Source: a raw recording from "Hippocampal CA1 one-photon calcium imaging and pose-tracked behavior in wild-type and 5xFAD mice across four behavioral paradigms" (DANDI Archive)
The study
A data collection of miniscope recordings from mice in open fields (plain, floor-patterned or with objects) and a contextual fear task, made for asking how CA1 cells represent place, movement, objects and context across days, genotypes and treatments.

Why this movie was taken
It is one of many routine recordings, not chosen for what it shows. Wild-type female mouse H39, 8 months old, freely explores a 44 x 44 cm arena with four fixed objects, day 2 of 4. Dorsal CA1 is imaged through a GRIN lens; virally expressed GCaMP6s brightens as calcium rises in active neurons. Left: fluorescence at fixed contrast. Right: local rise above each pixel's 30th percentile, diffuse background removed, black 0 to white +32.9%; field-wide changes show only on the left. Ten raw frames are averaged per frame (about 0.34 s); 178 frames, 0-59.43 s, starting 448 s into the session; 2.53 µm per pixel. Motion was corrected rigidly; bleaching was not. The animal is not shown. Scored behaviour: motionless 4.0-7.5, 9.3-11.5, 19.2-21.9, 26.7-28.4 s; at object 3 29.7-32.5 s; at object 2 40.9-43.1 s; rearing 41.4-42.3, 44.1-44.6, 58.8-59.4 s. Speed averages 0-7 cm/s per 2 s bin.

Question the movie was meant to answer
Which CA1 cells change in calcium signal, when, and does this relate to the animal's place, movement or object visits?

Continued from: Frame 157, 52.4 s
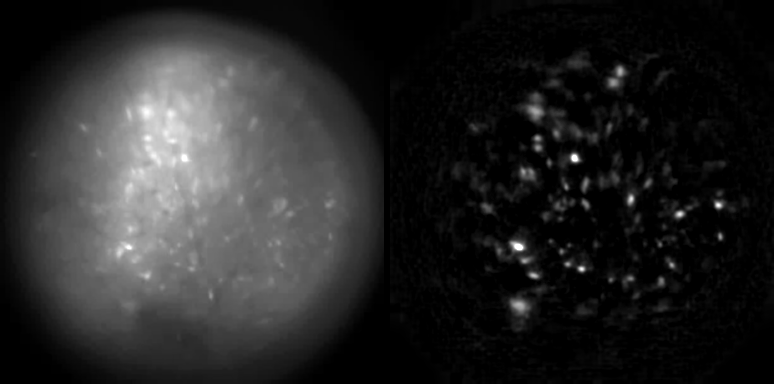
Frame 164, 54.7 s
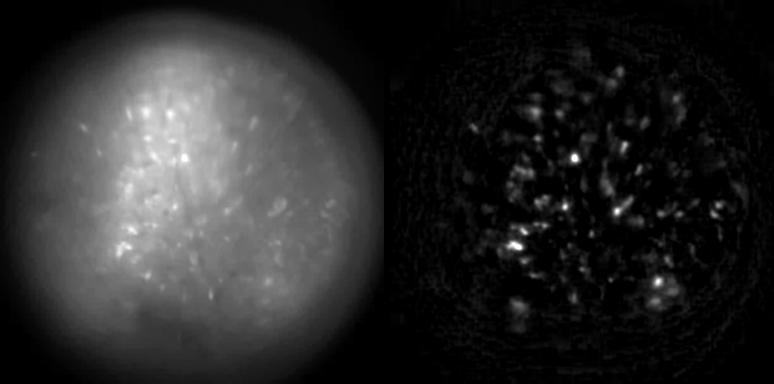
CA1 keeps two cells strongly active while new ones join in turn as H39 runs from the wall into the centre zone at 53.7 s, at about 6 cm/s, with no scored pause, rear or object contact. The cell above the centre and the one on the lens-border side that became intense by 51.7 s both stay bright to 54.7 s, probably through continued spiking. Other cells across the field dim, as expected when calcium clears.

The recruits are staggered. A cell on the far side of the centre switches on by 53.7-54.1 s and then eases; another below it stands out at 54.4 s, and a compact cell near the opposite rim emerges from a diffuse glow and is bright by 54.7 s. That glow, present by 54.1 s, may be neuropil or deeper cells active with it, or scattered light. All three start at or after her entry into the centre, so place or speed fits their timing, but internal sequences remain possible and one crossing cannot decide.

The two persistent cells began along the wall, so they do not depend on the centre. A hazy central patch peaks around 53.7 s and fades; without measurable tissue displacement, it is probably neuropil or out-of-focus cells briefly active as she crosses.

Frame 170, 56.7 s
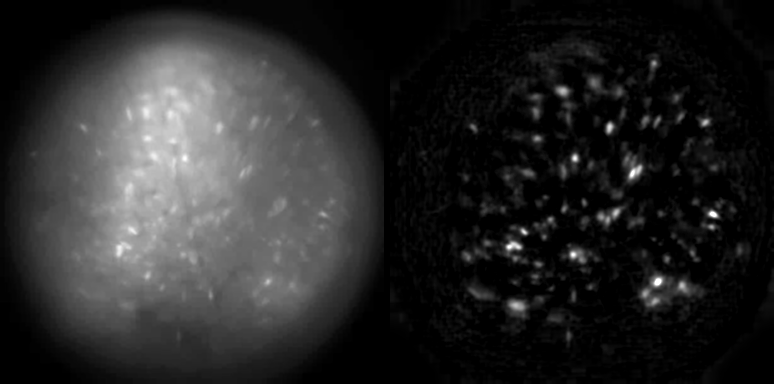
CA1 broadens its active set as H39 finishes crossing the centre and returns to the wall at 55.7 s, while the two cells that dominated the last few seconds wane. The cell above the centre and the one on the lens-border side stay strong to about 55.7 s, then dim, as expected when spiking eases and calcium clears. The compact cell near the opposite rim remains bright, so it probably keeps spiking, and signals beside it strengthen.

Recruitment is again staggered. A cell beyond the one above the centre is faint at 55.4 s and intense by 55.7 s, suggesting a burst. It is the cell that burst at 46.7 s, also during a fast centre crossing, so speed or central position may drive it; two crossings are too few to tell which. Another toward the far rim rises over the same time and persists. Two adjoining slender spots build from 56.1 s and are strong by 56.7 s, as if spikes were summing.

Many small spots, including a row where an elongated cell is fading, sharpen together by 56.7 s, when the count of bright spots has risen by about a third. Any tissue shift is only about 0.3 µm, so it may sharpen the weakest spots, but most of the broadening is probably real recruitment.

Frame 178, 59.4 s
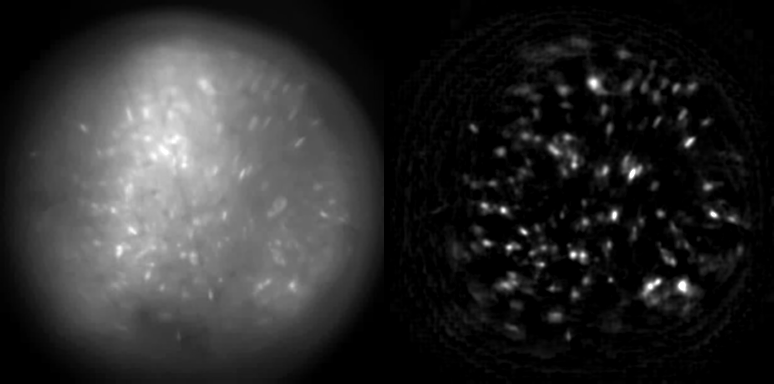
CA1 keeps a broad active set and goes on exchanging its members as H39 reaches a corner at 57.9 s and rears from 58.8 s. The number of bright cells was already high by about 57 s and barely changes at the rear. The compact cell near the rim gains a neighbour that surges between 56.7 and 57.8 s and stays intense as the first shrinks, so this is probably a second active cell, not scattered light. The two adjoining slender spots also stay strong, and a cell on the far side of the centre switches on by 57.8 s; these precede the scored rear and the corner, so neither started them.

Around the rear, a central cell inconspicuous at 58.4 s is bright by 59.1 s, as after a burst. One near the upper rim and a slender one across the field strengthen through 59.4 s. Rearing, the movement leading into it or the corner itself could recruit them. The two cells that flared during the first rear, at object 2, stay dim here as they did in the second, so they do not signal rearing as such.

A cluster above the centre emerges only at 59.4 s, with diffuse glow. It may be neighbouring cells and neuropil becoming active, but a tissue shift of about half a micrometre may contribute.

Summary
CA1 cells turn CA3 and entorhinal drive, shaped by inhibition, into sparse firing. Spikes admit calcium and brighten GCaMP6s, which outlasts the firing by a second or more. Throughout the movie, a few cells fired strongly while the active set kept changing. For the first 14 s H39 stayed almost still in a corner, yet activity thinned and passed between cells. As she left, staggered recruitment followed (14-18.8 s). The population re-engaged broadly around 23.2 s, as she moved from centre to wall, and more modestly by 28.9 s. Recruitment was broad during the object 3 visit and peaked as it ended (about 32.5 s), then subsided by 35.6 s. At object 2 there was no such broad response: two cells became intense at 41.6 s as she reared, and a third by 43.3 s as the visit ended. Some cells fired again later, and activity was widespread from about 57 s, before the last rear. The diffuse glow of the whole field rose and fell by roughly 8-17%, partly with speed. Tissue shifts were under a micrometre and could inflate only the weaker spots.

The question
Partly. The movie shows clearly that individual cells change and when: strong, isolated transients stand out at 19.8, 45.0 and 59.4 s, and many rises are too large and local for bleaching or focus. The relation to behaviour is suggestive. Diffuse fluorescence followed speed (correlation about 0.66 across 2 s bins) and local activity did so less closely (0.40, or 0.54 two seconds later), in line with more CA1 calcium events during running in other work (PMC10641898). Object contact alone did not recruit the population, because object 2 lacked the response seen at object 3. The cells of the first rear stayed dim in the next two, so rearing alone did not drive them. A few cells hint at place or speed: one burst in two fast centre crossings (46.7 and 55.7 s), and two others each began twice as she moved along a wall. In other mice, most CA1 cells are sensitive to the centre or to mobility (PMC9744181). Active sets in different corner stays did not resemble each other, but the corners may differ. Place tuning needs her path and repeated visits.

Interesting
1. Field-wide glow tracked speed, and quieting before the pauses at 19.2 and 26.7 s began as she slowed or entered a corner. Yet the early fall (0-3 s) came while she was nearly still. It may report neuropil drive linked to movement and arousal, or blood flow and illumination. Fairly sure of the correlation, unsure of the cause; a calcium-independent reference channel with theta and pupil recordings would test it.

2. Some cells began firing within pauses (for example at 5.4, 9.4, 19.5-20.5 and 21.2 s). They could encode the stopping place, as CA1 place cells can during immobility in head-fixed mice (PMC13400744), or join sharp-wave ripple activity. Fairly sure they brightened, unsure why; comparing stops at different places, with simultaneous ripple recordings, would separate these.

3. Neighbouring spots sometimes became active together, but similarity was weak and confined to spots less than about 30 µm apart (mean correlation 0.19, near zero beyond 50 µm). That is what scattered light or one cell counted twice would give, and two-photon imaging in freely moving mice found no local clustering of place fields (PMC12933062). Low confidence in real local groups; source extraction with neuropil correction and two-photon imaging would test it.

